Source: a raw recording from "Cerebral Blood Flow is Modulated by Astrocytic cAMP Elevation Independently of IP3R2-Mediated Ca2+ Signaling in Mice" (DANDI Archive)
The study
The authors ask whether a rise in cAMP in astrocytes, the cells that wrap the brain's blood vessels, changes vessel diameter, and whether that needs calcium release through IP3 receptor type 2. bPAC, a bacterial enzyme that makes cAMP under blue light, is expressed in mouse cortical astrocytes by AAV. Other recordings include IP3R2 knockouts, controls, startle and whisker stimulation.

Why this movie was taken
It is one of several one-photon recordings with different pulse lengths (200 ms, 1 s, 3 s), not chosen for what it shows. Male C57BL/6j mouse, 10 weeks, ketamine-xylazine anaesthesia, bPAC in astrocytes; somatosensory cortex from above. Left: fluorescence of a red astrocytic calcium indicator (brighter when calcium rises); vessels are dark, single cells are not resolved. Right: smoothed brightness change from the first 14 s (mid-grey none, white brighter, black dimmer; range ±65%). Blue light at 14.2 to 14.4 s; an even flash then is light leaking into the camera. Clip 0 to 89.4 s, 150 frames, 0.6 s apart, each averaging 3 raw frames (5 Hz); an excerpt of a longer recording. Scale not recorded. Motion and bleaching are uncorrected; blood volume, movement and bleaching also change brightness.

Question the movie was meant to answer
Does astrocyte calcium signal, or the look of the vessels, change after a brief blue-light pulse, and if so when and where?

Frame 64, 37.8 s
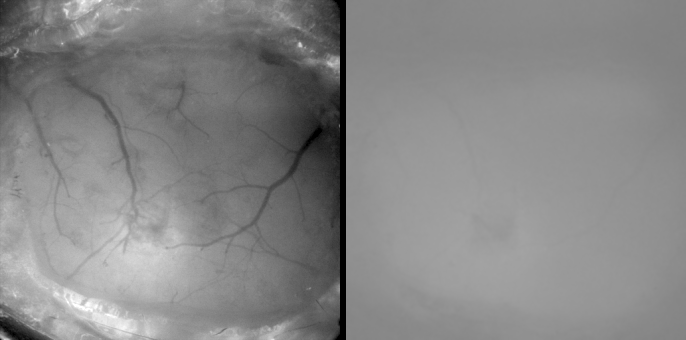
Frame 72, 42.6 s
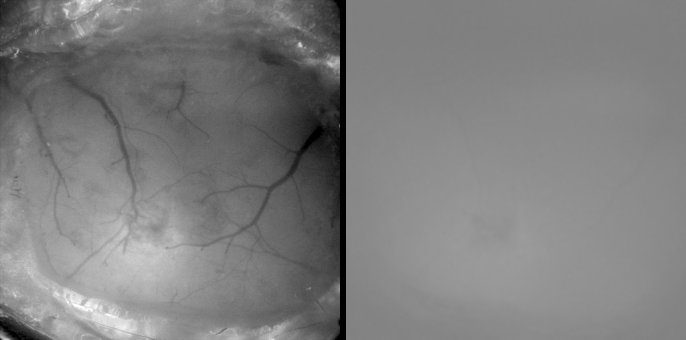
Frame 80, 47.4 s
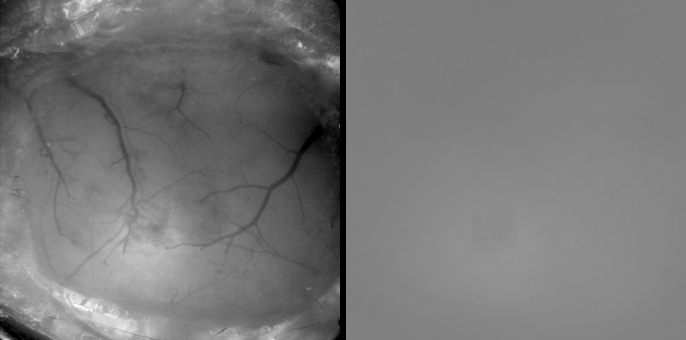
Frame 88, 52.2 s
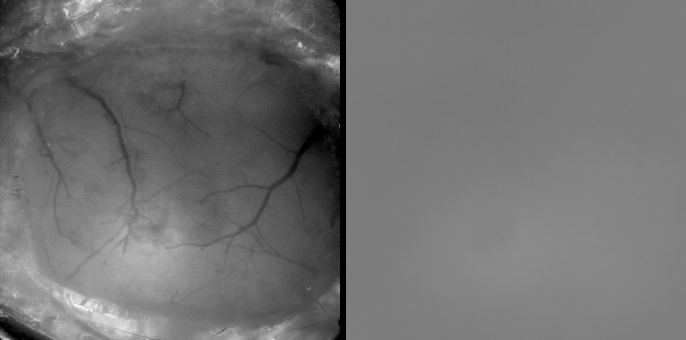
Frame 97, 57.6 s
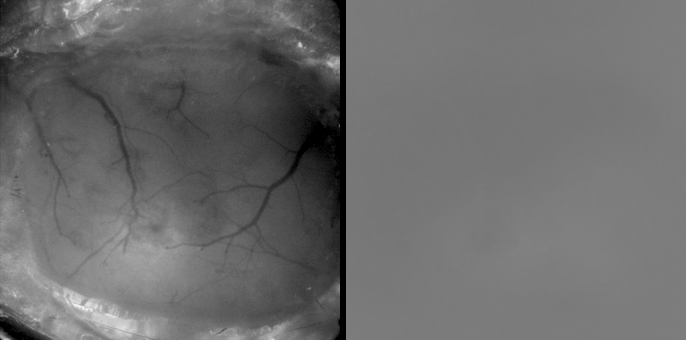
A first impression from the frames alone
Recovery is staggered across the cortex although the rise was nearly simultaneous. Seen: the upper cortex and left trunk area cross baseline at about 47-49 s, tissue toward the right vessel about ten seconds later. A uniform dimming would make weak responders cross first, which could explain the upper cortex. It does not explain the left vessel region, which rose to about 60% yet crossed before the right side, which rose less. Inference: either calcium is cleared more slowly on the right, or a slow vascular or metabolic change reaches territories in sequence.

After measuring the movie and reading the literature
Signal fades sooner at top than lower right
After a blue flash brightens astrocytes across a mouse's cortex almost at once, the glow sinks back past its starting level about seven seconds sooner in the upper part than beside the right vessel, for reasons these recordings cannot settle.

What could not be tested comes first: there is no bPAC-negative control, no blood-volume channel and no measured lamp or expression profile, so the cause stays open.

A 200 ms blue flash makes the astrocyte indicator brighten almost simultaneously across this mouse's cortex. Recovery is staggered. The upper cortex returns to its starting level at 48.8 s, the left side at 51.6 s, and tissue by the right vessel at 56.0 s, identical in the unsmoothed panel. The gradient is smooth, mainly top to bottom, and far above noise. Motion, smoothing and frame averaging cannot produce it.

The first reader's key argument holds. Upper and right regions peak almost equally and both stand at 12.02% at 36 s, yet at 48 s they are at 0.6% and 5.3%. Peak size explains 6% of crossing-time variance. Early decay is nearly equal across the cortex, so the slow tail differs.

Upper precedes right in 5 of 6 movies, once by only 1.4 s, and in 3 of 4 animals. Left precedes right in 3 of 6. No vessel-territory boundary appears. This does not support a fixed left-to-right sequence.

Uneven effective stimulation is my leading explanation, at about 35%. Lengthening the pulse from 200 ms to 1 s delayed crossing by 18-27 s in all 7 regions of both of 2 animals, so dose probably lengthens the tail, with one recording per condition. The brightness step at the flash correlates with crossing at r = 0.87 in this movie. Much counts against it. The step differs by only 15% between upper and right, which predicts 1.8 s where 7.2 s is observed, and 0.1 s where 5.5 s is observed between upper and lower right. The correlation beats equally smooth random maps in 3 of 6 movies only. A movie's own light map is the best predictor in 1 of 6, flipped maps do better in three, and the 3 s movie shows no relation. Expression, which was not measured, would have to supply the rest.

A vascular contribution (about 30%) remains open. Cortical regions end about 5-8% below baseline without prior drift, and blue light alone can dilate arterioles (PMC5290324). Failing to see veins widen is weak evidence. Regional calcium clearance gets about 20%.

The source paper could not be opened. The nearest paper opened, PMC12440239, shows that optogenetic astrocyte calcium lasts longer with more light, in slices. What is left is a cortex-scale order of late recovery after bPAC: real in this movie, upper-first in most, unexplained, and of modest interest.

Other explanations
A. Slow vascular or metabolic absorption of unequal timing, about 30%. For: cortical ROIs sink to about -5 to -8% in the main movie and stay there although the pre-pulse baseline is flat (+0.24%); blue light alone dilates arterioles in naive mice, also under ketamine-xylazine conditions tested there (PMC5290324). Against: no width change seen at usable vein transects and vessel-minus-local signal at 45-57 s is 0.00 to -0.16%; but arterioles are unresolved, there is no positive control, and that study found veins unaffected, so these are weak. No territory boundary in the maps. The separating test, haemoglobin reflectance, cannot be run.

B. Regional difference in calcium clearance independent of dose, about 20%. For: tail shape differs at matched amplitude; measured light is too even. Against: early half-decay is nearly equal across the cortex; left-right order holds in only 3 of 6 movies.

C. Uniform dimming with weak responders crossing first, illumination drift or scattered edge light, about 12%. Against: matched pair, 6% of variance from peak, order kept after edge subtraction. For: scaled-plus-uniform model explains 47% in the main movie and 97% in other3 (with fitted amplitudes), and the non-cortical top edge crosses first.

D. Motion, clipping, smoothing or averaging artefact, about 3%; largely excluded.

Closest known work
Nearest: PMC12440239 (opened, passages): ChR2 astrocyte stimulation; longer light first widens the calcium response before return to baseline, then narrows it. Same: duration depends on light dose. Differs: brain slices for calcium, ChR2, no spatial map. What is left as new: a cortex-scale, mostly upper-first order of late recovery after bPAC, cause unknown.
PMC8019746 (opened, passages): Opto-alpha1AR-positive astrocytes have similar amplitude but longer decay than negative ones (36.7 vs 21.8 s). Differs: Gq, two-photon, single cells.
PMC5290324 (opened, passages): blue light dilates arterioles without opsins, veins unaffected; supports rival A.
PMC4468581 (opened, passages): ChR2 astrocytes; blood-flow rise spreads at 0.8-1.1 mm/s. Differs: flow onset, not calcium recovery.
PMC12119086 (opened, passages): haemodynamic occlusion is spatially uneven; supports rival A.
PMC4804173 (opened, passages): transcranial astrocyte calcium surges with tDCS; no regional recovery order in the passages read.
PMC10487464 (opened, passages): macroscope vessel imaging after optogenetic astrocyte stimulation; no calcium recovery map in the passages read.

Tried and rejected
Motion (at most 0.08 px). Smoothing: unsmoothed panel gives the same times. Peak plus uniform offset. Edge subtraction: upper-before-right kept with both references in the main movie, but edges contain scattered cortical light, and in other4 and other2 some ROIs then gave no crossing or implausibly early ones. Vein transects: some barely crossed a vessel (dips of 0.5-0.7%); no positive control. Time of steepest late fall: 39.6-54 s in the main movie, dominated by shared dips elsewhere, so not evidence of a travelling front. First light map used the wrong frame (index 23, before the leak); discarded and redone with index 24. Light dose as sufficient cause: failed the size test, so its probability was lowered from 50 to 35%. Late level as predictor (R2 0.79 with peak) not taken as causal: the most negative areas tend to cross latest, opposite to an offset. A check returned no output and was rerun as a check.

